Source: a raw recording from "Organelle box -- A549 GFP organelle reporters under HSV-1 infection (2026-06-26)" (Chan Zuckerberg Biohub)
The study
Live A549 human lung adenocarcinoma cells, each well carrying one GFP-tagged organelle marker, are left uninfected or given mCherry-tagged herpes simplex virus 1 (HSV-1) at MOI 3 and imaged by spinning-disk confocal.

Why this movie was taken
It is one of 32 infected fields (wells B3, C3) with this marker, beside 9 uninfected fields (well A3); this one is from well C3. It was not chosen for what it shows, and fields of one well may overlap. Top left: GFP-SLC3A2, a plasma membrane marker, as a maximum projection that may not span the cells' whole depth. Top right: label-free phase reconstructed from brightfield, one plane. Bottom left: the virus's mCherry, which fills infected cells, one plane. Bottom right: Hoechst (DNA), one plane. Seven frames, at 0, 3, 6, 9, 12, 15 and 18 h after virus was added; 0.352 µm per pixel. Cells can move, divide or detach unseen between frames. Fluorescence is shown at fixed contrast with gamma 0.7, and the brightest parts can saturate. Bleaching, drift and focus are not corrected.

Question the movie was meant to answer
What, if anything, changes in the plasma membrane marker, cell shape, viral mCherry and DNA stain over 18 h after HSV-1 is added, and when?

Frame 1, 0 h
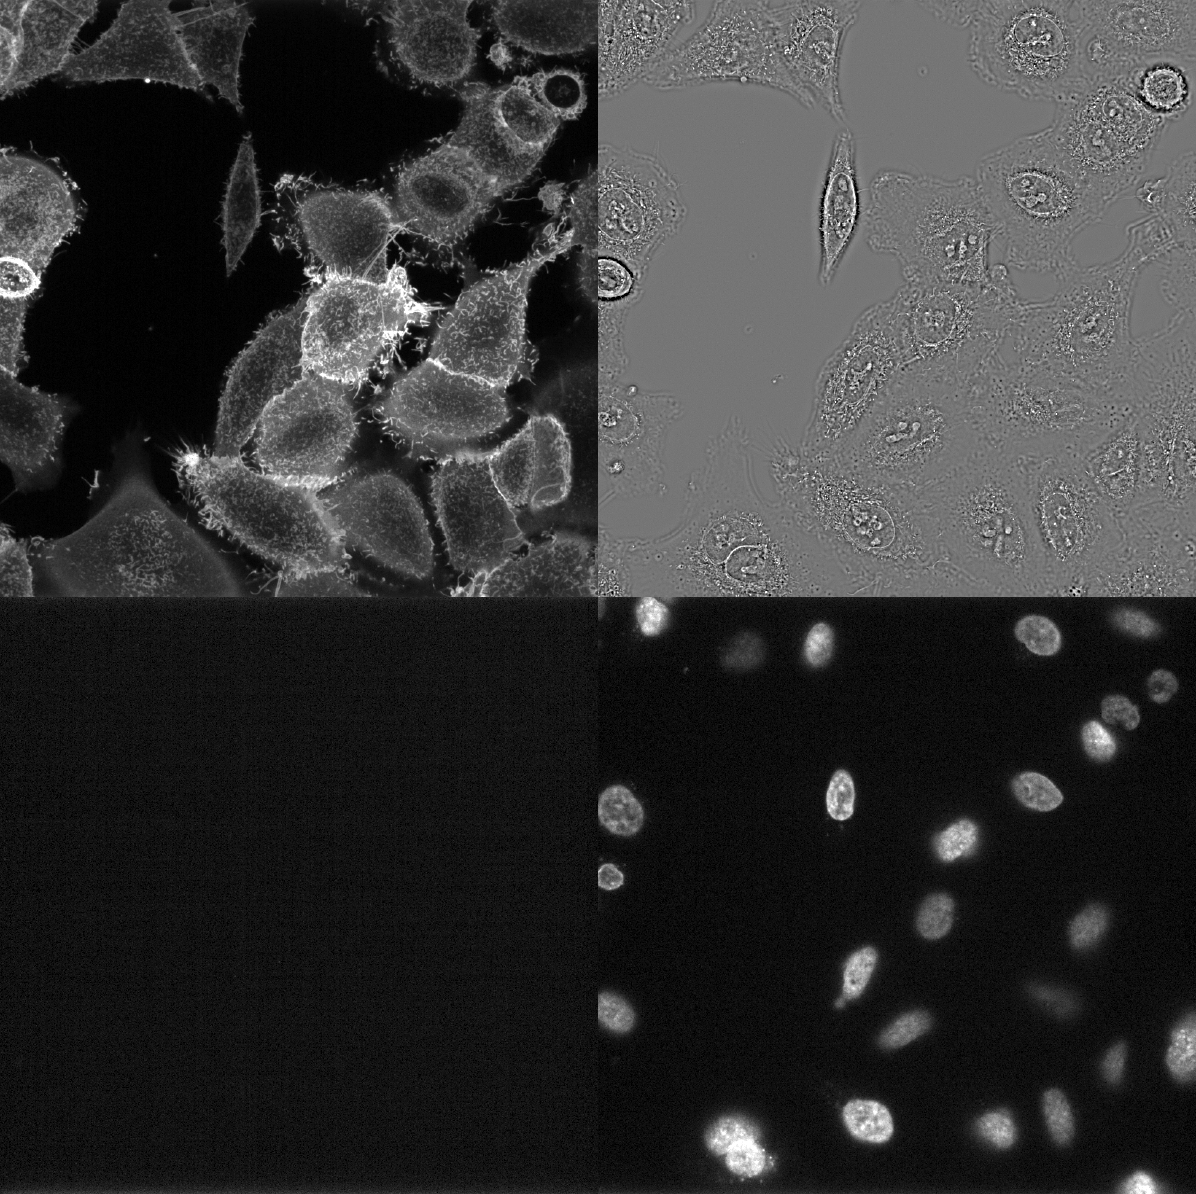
These A549 lung epithelial cells carry GFP on SLC3A2 (CD98 heavy chain), a single-pass surface glycoprotein that escorts amino-acid transporters such as LAT1 to the plasma membrane and binds integrin β tails, so the marker outlines the cell surface and its folds. In other work, HSV-1 binds surface receptors such as nectin-1, fuses with a cell membrane and sends its genome into the nucleus, where viral transcription and DNA replication reorganise chromatin. The experiment asks how surface, shape and DNA change as that program runs; mCherry will report viral gene expression, not entry itself.

At 0 h the cells look like a subconfluent, adherent epithelial culture. Most are flat and spread, with SLC3A2 on short microvillus-like projections over their upper surfaces, on fine filopodia or retraction fibres at free edges, and concentrated where neighbours' membranes meet. One cell in the central cluster is much brighter, probably from higher expression or a more folded surface. Nuclei are mostly smooth ovals with textured Hoechst staining, and phase shows nucleoli inside them. No cell has detectable mCherry, as expected before viral expression. A few cells are already rounded, so rounding alone cannot be credited to the virus later.

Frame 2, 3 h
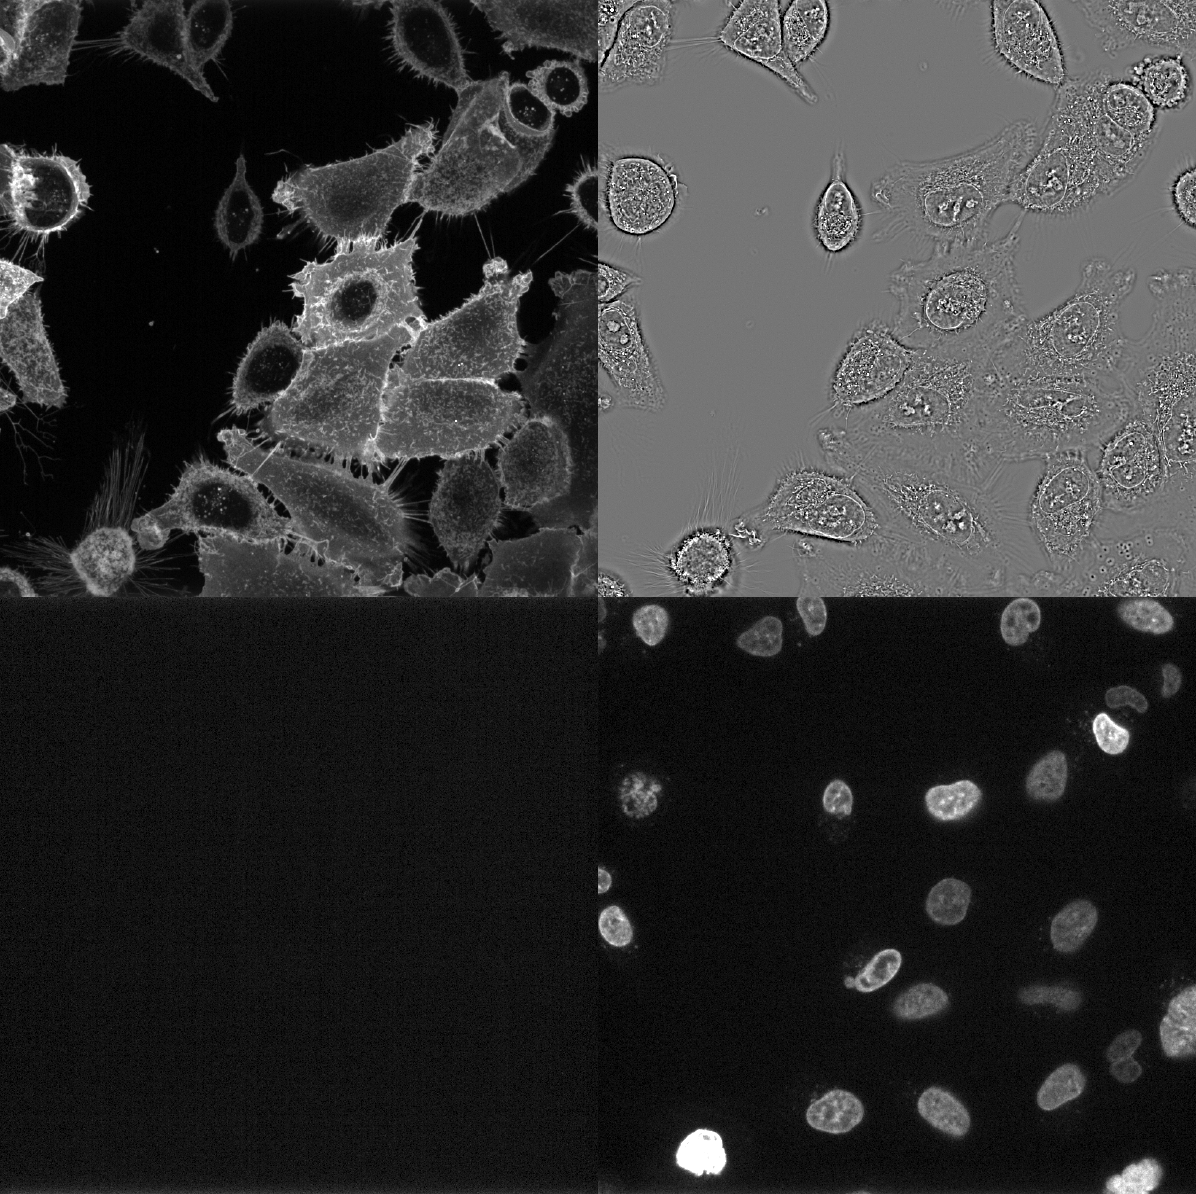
The culture is remodelling its adhesions while viral reporter expression remains undetectable: mCherry is still absent from every cell, so entry and early transcription could be under way unseen. Many cells have pulled in or shifted, leaving straight SLC3A2-positive retraction fibres and comb-like membrane bridges between neighbours, although others, including the bright central cell, stay spread. Several nuclear regions now look dark in SLC3A2, probably because these cells have thickened and their tops lie outside the projection, rather than because they lost the protein.

The broad lower-left cell has apparently rounded up, its fibres marking its former footprint and its Hoechst now a very bright, compact mass; mitosis or death could both explain this. A rounded cell at the left edge has clumped DNA, suggesting early mitosis. One nucleus beside the central cluster has rim-enriched DNA. HSV-1 can marginate chromatin, but one nucleus this early, without mCherry, is weak evidence.

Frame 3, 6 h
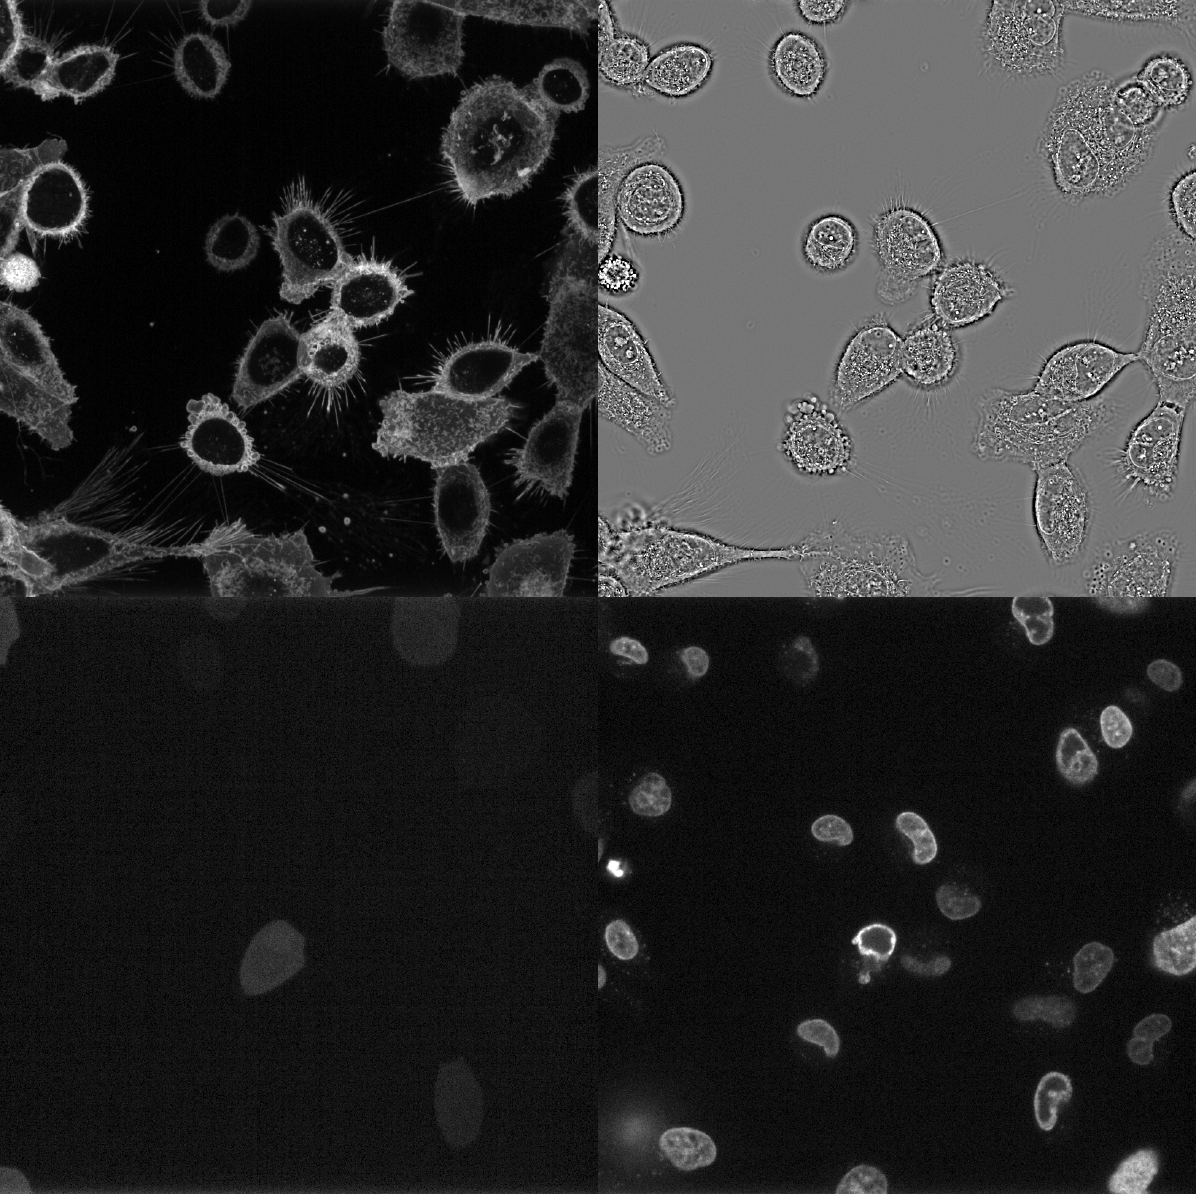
Viral gene expression has begun: mCherry is now faint but above background in several cells, brightest in the cell on the left of the central cluster. This cell's nucleus had rim-enriched DNA at 3 h, and its Hoechst is now a bright shell around an almost empty interior. Two or three other mCherry-positive cells show milder hollowing, so the early rim was probably a real sign of infection. In other work, expanding HSV-1 replication compartments push host chromatin to the nuclear edge (PMC6832731).

The central sheet has meanwhile contracted and largely lost its junctions: SLC3A2-covered area has dropped from about half to under a third of the field, whereas uninfected cells keep spreading over the same hours. Cells have rounded, leaving SLC3A2-lined retraction fibres over their former footprints, and one is blebbing. SLC3A2 still lines their surfaces. Many rounded cells lack detectable mCherry, so contraction precedes detectable reporter in them.

The left-edge cell called early mitotic has not visibly divided and its nucleus looks intact, weakening that reading. Below it, a small cell with condensed DNA is probably dying. The lower-left cell that rounded at 3 h has apparently lifted off: a blurred Hoechst glow lies above its remaining fibres, favouring death or detachment over mitosis, though its identity across the gap is not certain.

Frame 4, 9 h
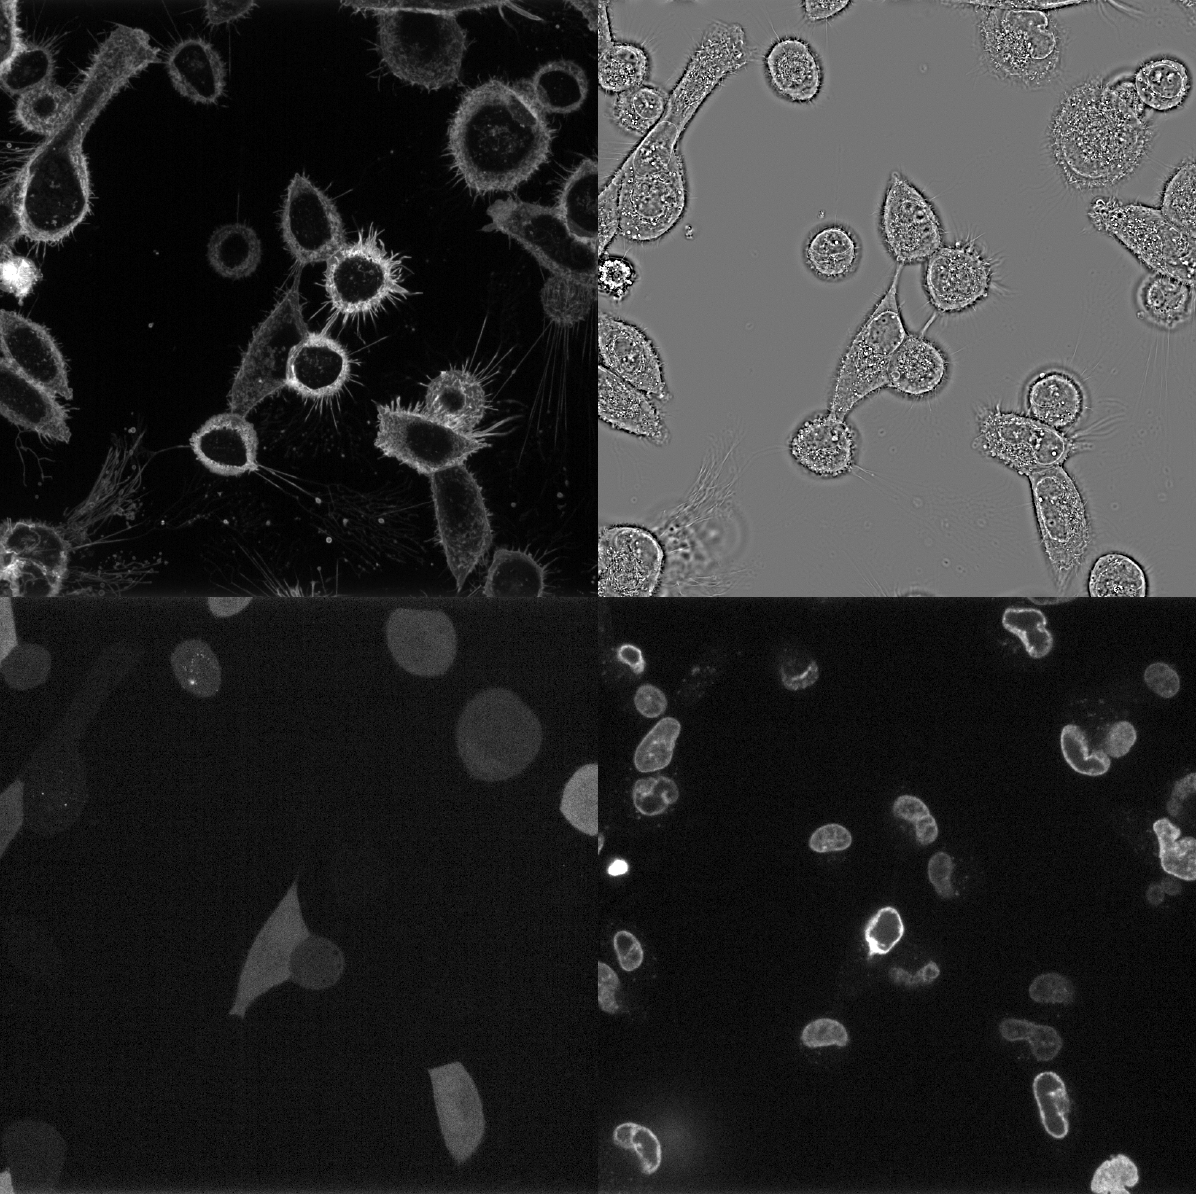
Viral expression is rising unevenly through the population. mCherry has grown in the cells that had it at 6 h, including the large upper-right cell that was then barely above background, and now appears in others, such as the right-hand partner of the first strong expresser. Cells probably started expressing at different times because of differences in viral dose or cell state; in other work, onset of an HSV-1 reporter varied by more than 3 h between cells (PMC5671993). More nuclei now have a Hoechst rim around a darker interior, notably in the brightest lower-right cell, consistent with viral replication compartments displacing chromatin.

Contraction does not track mCherry cell by cell. The two brightest expressers inside the field are elongated, with short projections and modest SLC3A2, while two strongly SLC3A2-positive rounded cells in the same cluster have little or no mCherry. One of these was blebbing at 6 h and is now smooth with an intact nucleus, so that blebbing was reversible.

Elsewhere flat cells have narrowed or withdrawn, leaving fibres and vesicle-like SLC3A2 remnants on the substrate, yet one upper-left cell has extended a long process. Two touching nuclei lie in its single faint mCherry fill, where one nucleus was seen at 6 h; overlap, an already binucleate cell or fusion could explain this. The small condensed cell remains compact, supporting death.

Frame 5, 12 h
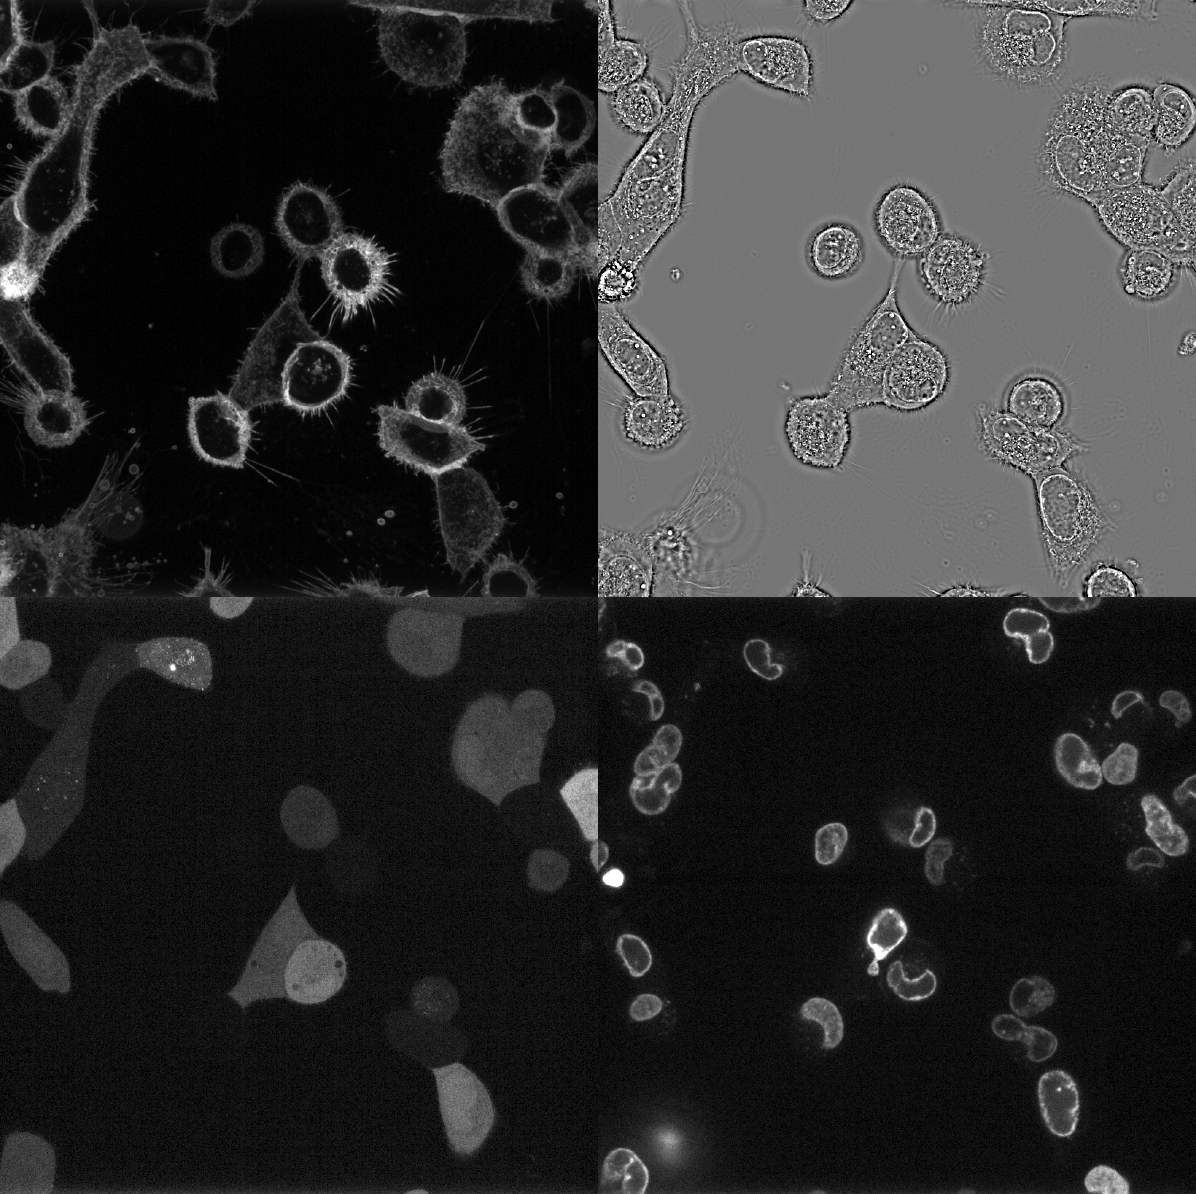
Viral gene expression has spread to most cells and rises fastest in late starters. The right-hand partner of the first expresser was faint at 9 h but now exceeds it, while the first is no brighter than at 9 h. The upper central cell and the small rounded cell at lower right have also turned positive, so delayed expression explains some earlier negatives.

Nuclear reorganisation is widening too. The late partner's Hoechst now forms a thin, crescent-like rim around a dark interior, probably where replication compartments displaced chromatin. The first expresser's nucleus has a DNA-containing bud on a short neck; a similar bud was there at 0 h, before any mCherry, so viral expression need not have caused it. The rounded lower cell of the cluster keeps a crescent nucleus without clear mCherry, so nuclear shape and reporter do not match perfectly.

Contraction has not simply progressed: the upper-left punctate cell and the bright lower-right cell have spread. SLC3A2 persists at surfaces and contacts, but the late partner has a new central cluster of SLC3A2-positive puncta, possibly endocytic or secretory vesicles, or surface folds.

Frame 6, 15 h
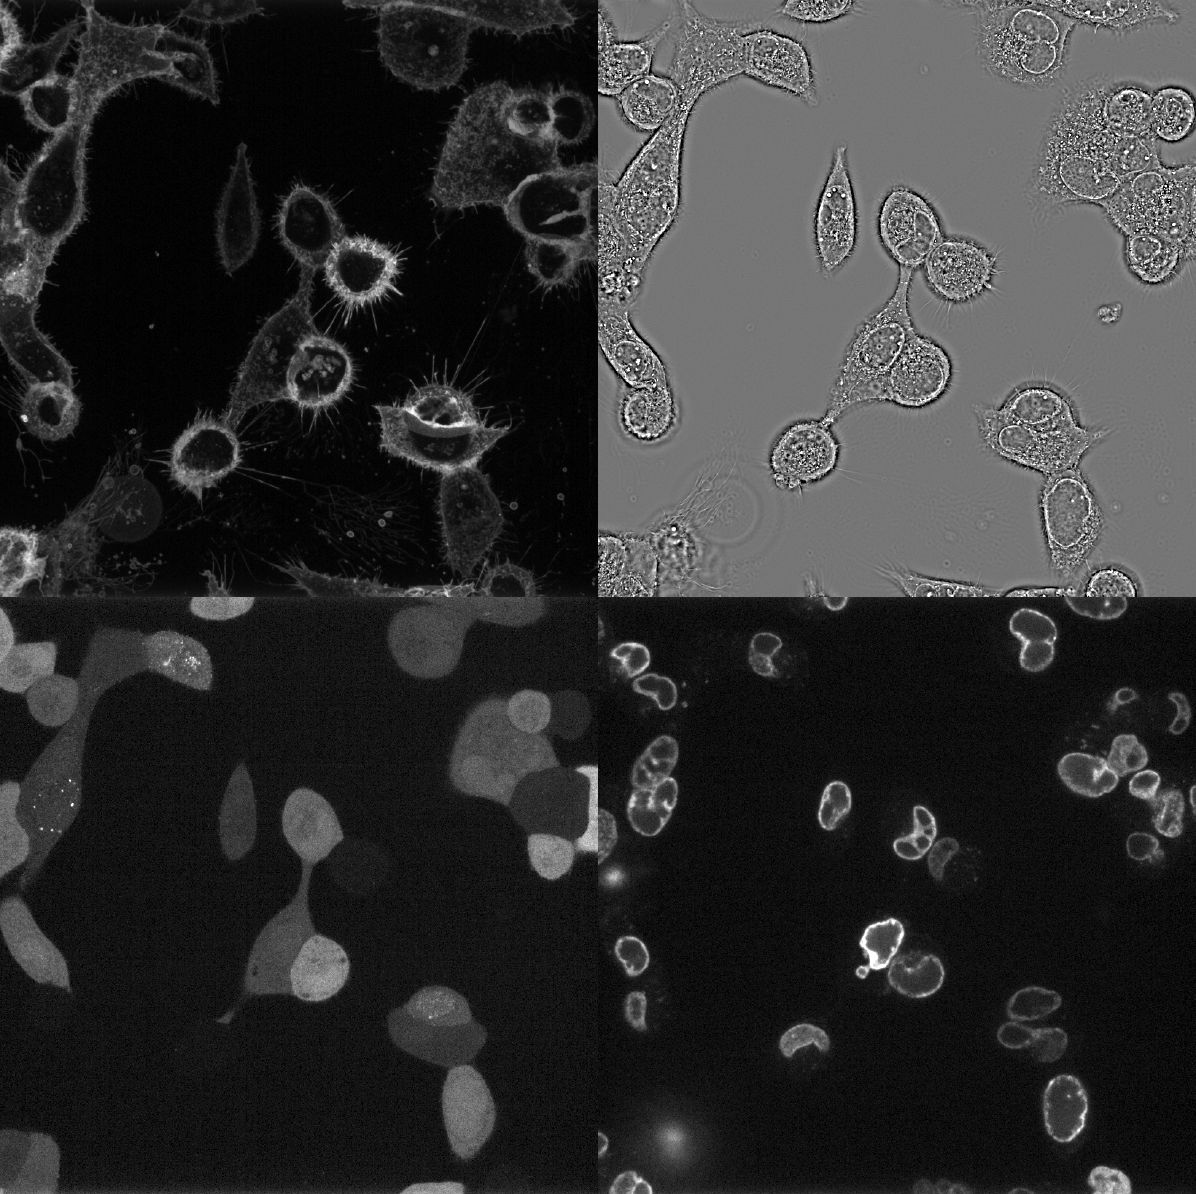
Late-starting cells now drive the rise in viral expression while the earliest ones plateau. The upper central cell and the small rounded cells at lower right and right have brightened strongly. The first expresser is unchanged since 9 h and the early lower-right cell has nearly levelled off, whereas the first expresser's late partner is still rising, by roughly 40%. The isolated cell left of the cluster had no clear mCherry at 12 h; it is now positive and has gone from round back to the spindle shape it had at 0 h, so expression does not commit cells to rounding.

Nuclei keep reorganising. The late partner's crescent is now a larger, near-complete Hoechst ring, and the upper central nucleus has dark compartments divided by DNA strands, both consistent with growing replication compartments, though one plane could hide rotation. The first expresser's nuclear bud persists, joined by a narrow neck.

SLC3A2 stays at the surface, but the late partner's central puncta have become larger patches, either enlarged vesicles or folds. The crescent-nucleus cell has rounded further, still without clear mCherry. The condensed cell's Hoechst is blurred, probably by defocus.

